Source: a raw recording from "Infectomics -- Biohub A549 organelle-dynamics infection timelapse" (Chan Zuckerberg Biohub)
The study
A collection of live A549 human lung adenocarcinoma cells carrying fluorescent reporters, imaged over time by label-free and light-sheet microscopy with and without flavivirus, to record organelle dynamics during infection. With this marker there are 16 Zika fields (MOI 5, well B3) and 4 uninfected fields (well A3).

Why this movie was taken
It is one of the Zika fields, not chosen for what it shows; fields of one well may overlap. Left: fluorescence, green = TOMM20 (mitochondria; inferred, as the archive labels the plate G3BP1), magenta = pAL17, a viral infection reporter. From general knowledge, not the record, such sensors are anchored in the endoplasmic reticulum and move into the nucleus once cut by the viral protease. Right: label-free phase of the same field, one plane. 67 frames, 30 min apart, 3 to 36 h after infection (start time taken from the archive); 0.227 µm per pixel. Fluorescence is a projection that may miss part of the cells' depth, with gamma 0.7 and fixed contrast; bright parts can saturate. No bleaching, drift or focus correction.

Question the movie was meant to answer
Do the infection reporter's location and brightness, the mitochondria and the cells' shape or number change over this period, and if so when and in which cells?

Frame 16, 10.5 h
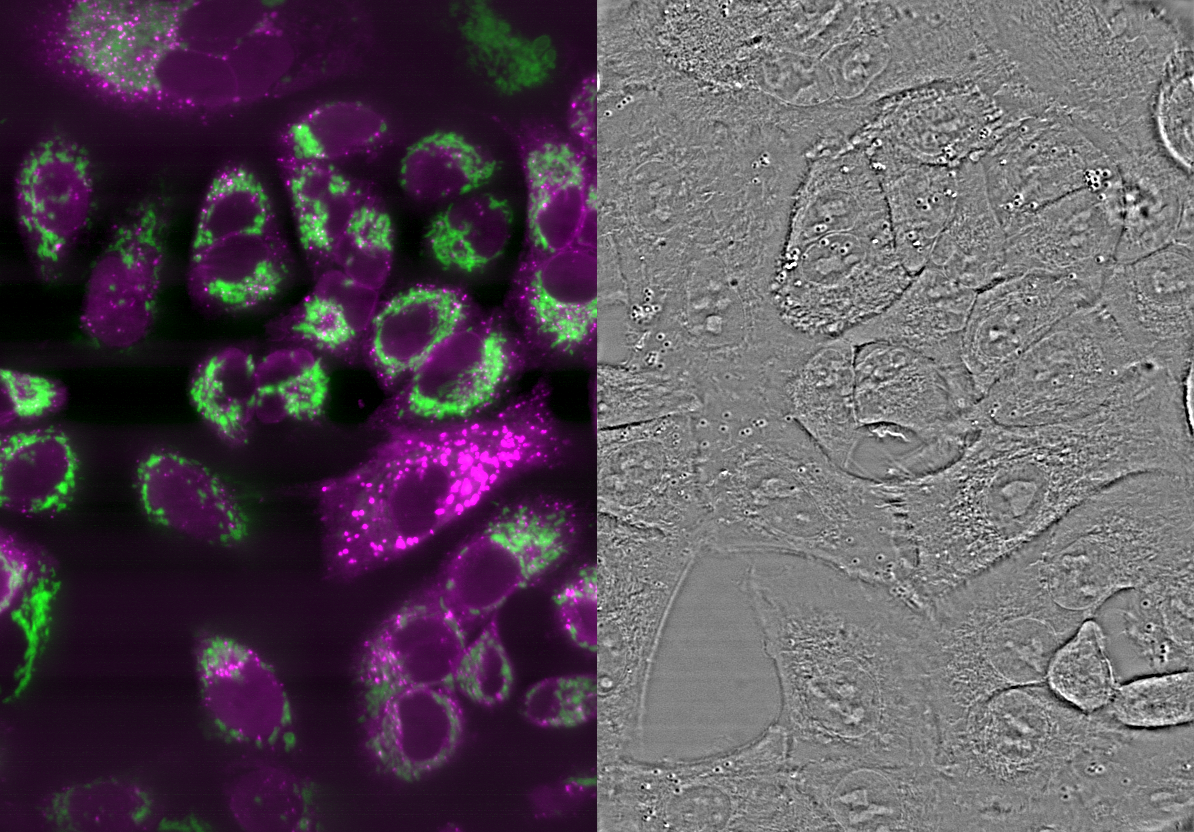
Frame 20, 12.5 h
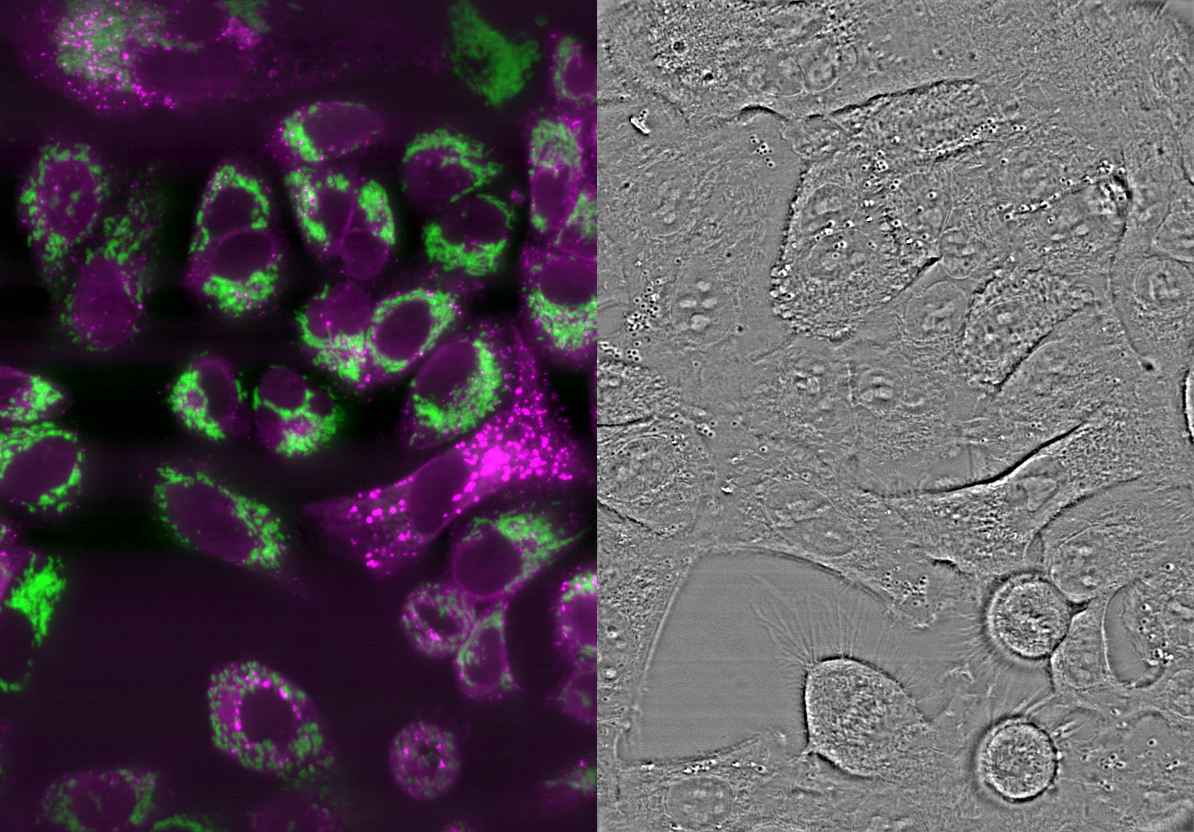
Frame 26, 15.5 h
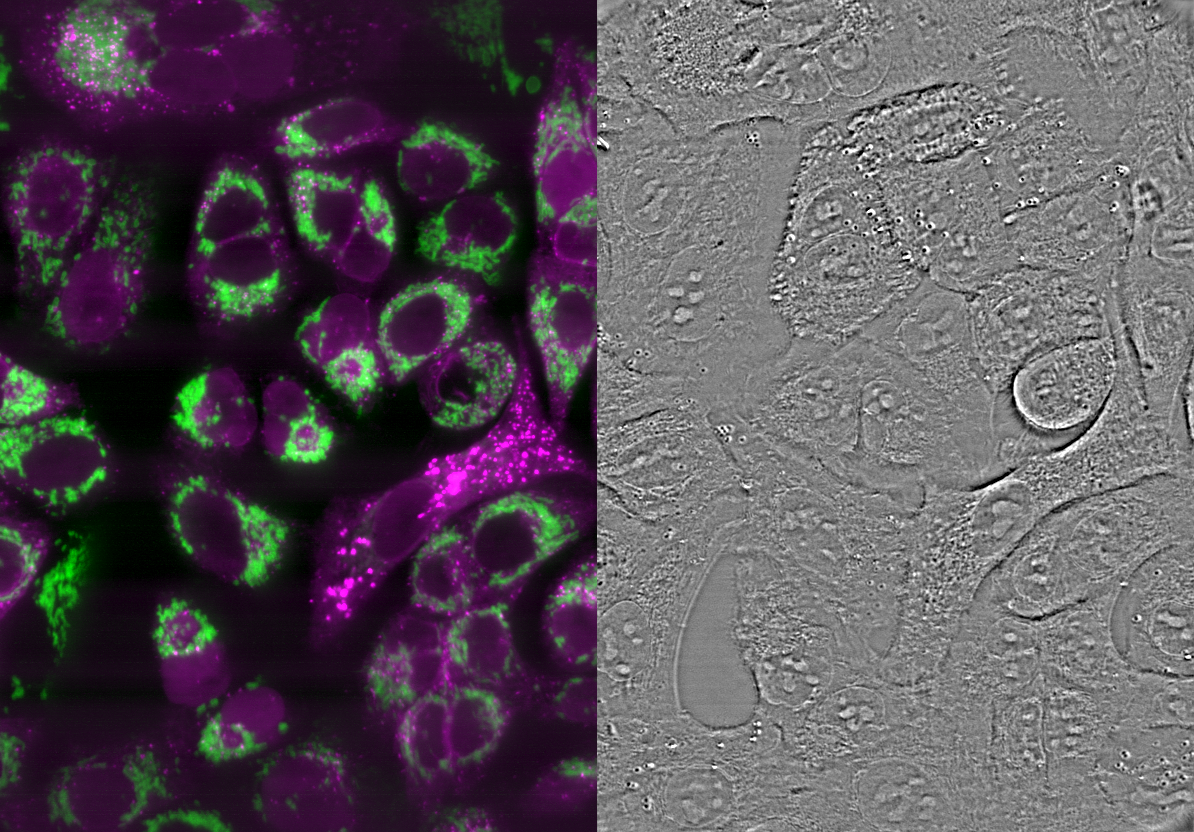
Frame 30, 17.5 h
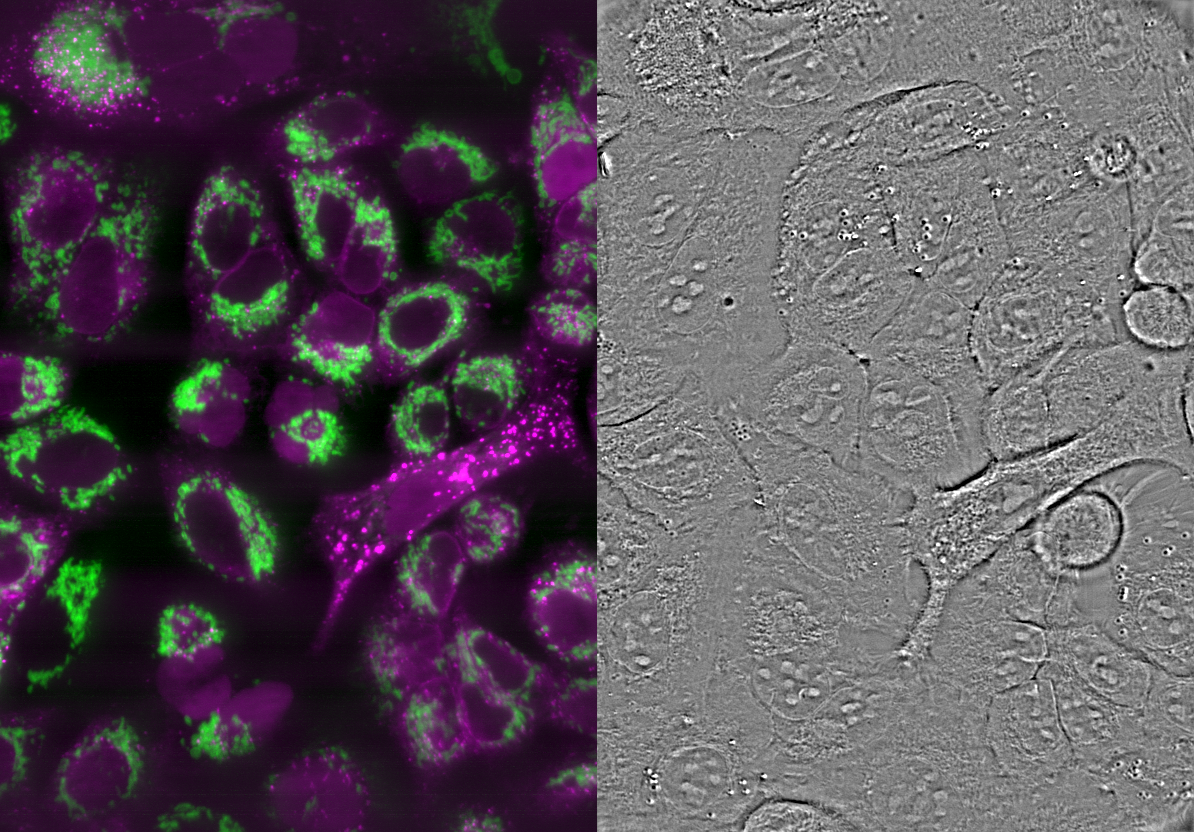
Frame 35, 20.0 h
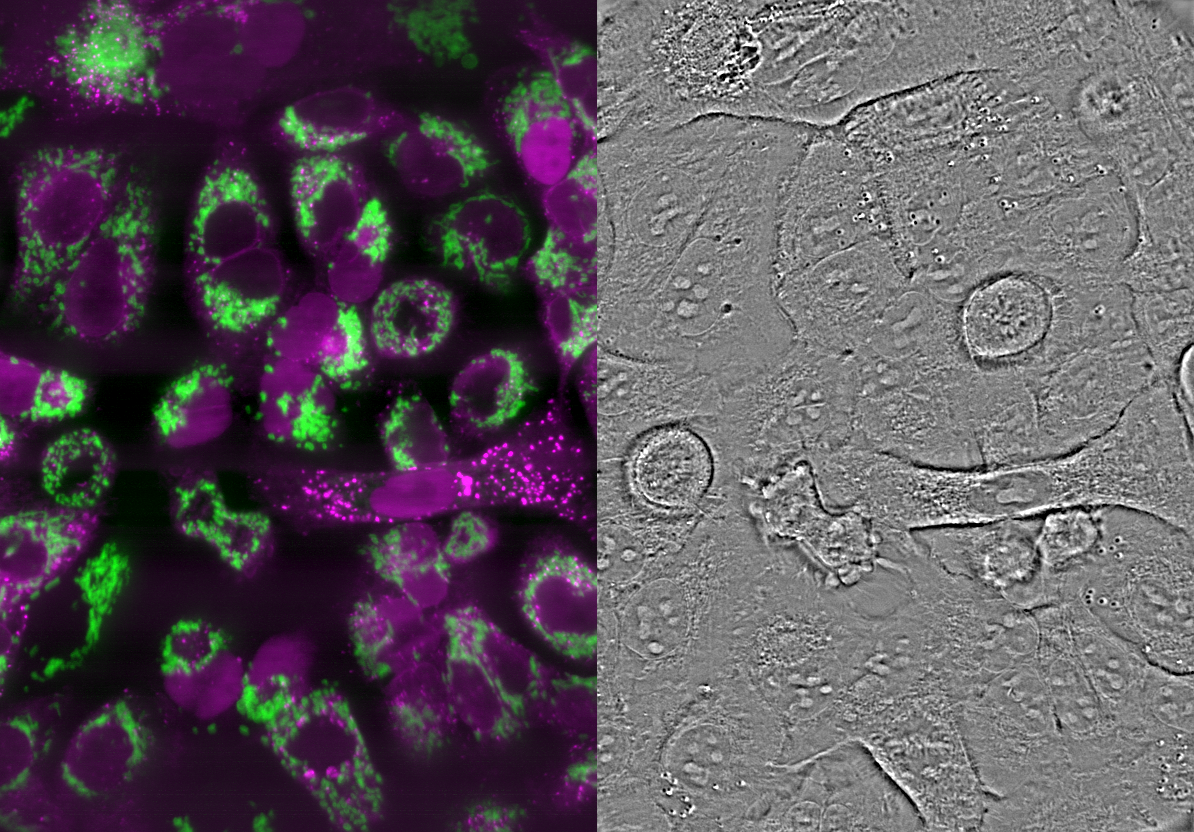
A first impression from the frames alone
Nuclear reporter state appears shared by sisters, so fate may be set before division. Seen: several sister pairs fill their nuclei together (lower sisters, lower central daughters, the two left cells), while both sisters of the pair born at 16 h stay dark beside filled neighbours. Inference: the mother's viral load, reporter dose or permissive state may be inherited, so patchiness could be clonal rather than random. Early-dividing central and lower lineages also keep a smooth haze after mitosis and never return to the dark-nucleus state, which may be the earliest sign of cleaved reporter. Few pairs are available, and the pair born from the elongated cell at 20.5 h may differ.

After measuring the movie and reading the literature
Sister cells often share infection signal, not always
In one Zika movie all 11 followed pairs of daughter cells both showed or both lacked the nuclear infection signal, but in two other fields only 4 of 6 pairs agreed, no more than chance, and the likeliest reason for sharing is that the mother was already infected or not.

The decisive test of the first reader's idea, adding virus after sisters are born, cannot be run here, and the agreement does not repeat above chance in the two other Zika fields opened. What remains is a strong pattern in one movie.

After Zika virus is added, the reporter leaves the cytoplasm and fills the nucleus of some A549 cells while neighbours stay dark. I followed 17 sister pairs from a seen mitosis. Fifteen agree: ten both fill, five both stay unfilled. In the main movie it is 11 of 11, against 5.3 for shuffled partners; elsewhere it is 4 of 6, against about 4.3. Distance does not explain the overall result: nearest unrelated cells at similar distance agree in 17 of 34, and sisters are more alike than such neighbours in 13 of 17 pairs. The result depends on the cut-off: at a stricter one 13 of 17 agree (p 0.08).

Timing is weaker. Filled sisters cross 2.5 h apart on average against 4.2 h shuffled, but after correcting for birth time and removing three pairs whose mothers were already filling, the difference disappears (p 0.27).

Two pairs split, one born at 4 h and one at 17.5 h. A fixed maternal decision does not predict that.

The haze claim fails as a rule. Central and left daughters pass through dark nuclei before filling. The lower pair's haze came from its mother, already rising before mitosis, as in two other pairs. Early ratios overlap between later-filled and unfilled daughters. Faint haze also occurs in uninfected fields, where no nucleus fills strongly.

I prefer ordinary inheritance of infection. Every filmed division came after virus was added. In three of ten filled pairs this is close to seen; in the other seven, and for the dark pairs, it is inference. A heritable permissive state would look the same.

Could the imaging have produced it? Projection can lay one cell over another or miss part of a nucleus, which affects crowded pairs and lobed nuclei, and a filled nucleus could be assigned to the wrong sister. Stripes and uneven background add noise to the ratio. None of these produces strong filling in mock, but hand choice of pairs could inflate agreement: three omitted pairs, all split, would bring p to 0.05. There is one well.

The record reports none of this. The nearest paper opened, PMC5850402, shows Zika reporter translocation in A549 cells without a sister comparison in the passages read.

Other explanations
1. Heritable host permissiveness or antiviral state (about 10%). For: 5 unfilled pairs stay dark among filled neighbours. Against: no host state measured; 2 splits; uninfected mothers explain the same.
2. Small-sample and selection effect of one movie (about 10%). For: 4 of 6 elsewhere equals chance; pairs hand-chosen; several crowded pairs omitted; cut-off matters. Against: 11 of 11 in main, paired neighbour test p 0.004.
3. Shared neighbourhood or local spread (about 5%). Against: nearest unrelated cells at similar median distance agree 17 of 34.
4. Reporter dose, thickness or shared age (about 5%). For: birth time correlates with crossing (rho 0.50, p 0.017), and timing synchrony vanishes after adjustment and removal of already-filling mothers (p 0.27). Against: mock fields do not fill.
5. Early haze as first cleaved reporter: unsupported outside the three mothers that kept rising.

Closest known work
NEAREST OPENED: PMC5850402 (passages): Zika protease reporter moving to the nucleus, in live imaging and in A549 clones. Same: translocation from about 8-9.5 h in individual cells, none in mock. Differs: no sister or lineage comparison in the passages read; mitosis named only as a possible use. Left as new: only the count of sister agreement under such a reporter.
PMC9640912 (passages): dengue reporter, translocation from about 8 h; no lineage result in passages read.
PMC12336820 (passages): flavivirus protease reporter kinetics, gradual nuclear rise; no lineage passage found.
PMC13307960 (passages): heritable macrophage states determine clonal susceptibility to Listeria; cites heritability in skin cells encoding resistance to viral infection. Same idea as the permissive state; different cells and pathogen.
Not opened, search abstract openings only: PMC6299096, sister fates alike under cisplatin, not from proximity; PMC6039982, A549 pedigree correlations under a toxin; PMC6146703, adenovirus genomes shared equally at mitosis; PMC4697819, phage carrier cell whose daughters differ.

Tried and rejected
Daughters of early-dividing mothers never having dark nuclei: rejected. Early haze as a general predictor: rejected. Neighbourhood as sole cause: not supported. Synchrony beyond shared age: not shown. First endpoint run misplaced some points, repeated with tighter search. Points still weak: one reading of pair born 29 h (0.38, on mitochondria); lower sister of the bottom-edge pair, cut by the frame edge (2.4-3.3 early, 0.3 at end); lobed nucleus of the middle central pair; some mock-daughter points, so no clean mock-daughter haze distribution was obtained. Crowded lower-right and right-edge pairs were left out. One search was refused when the quota ended.

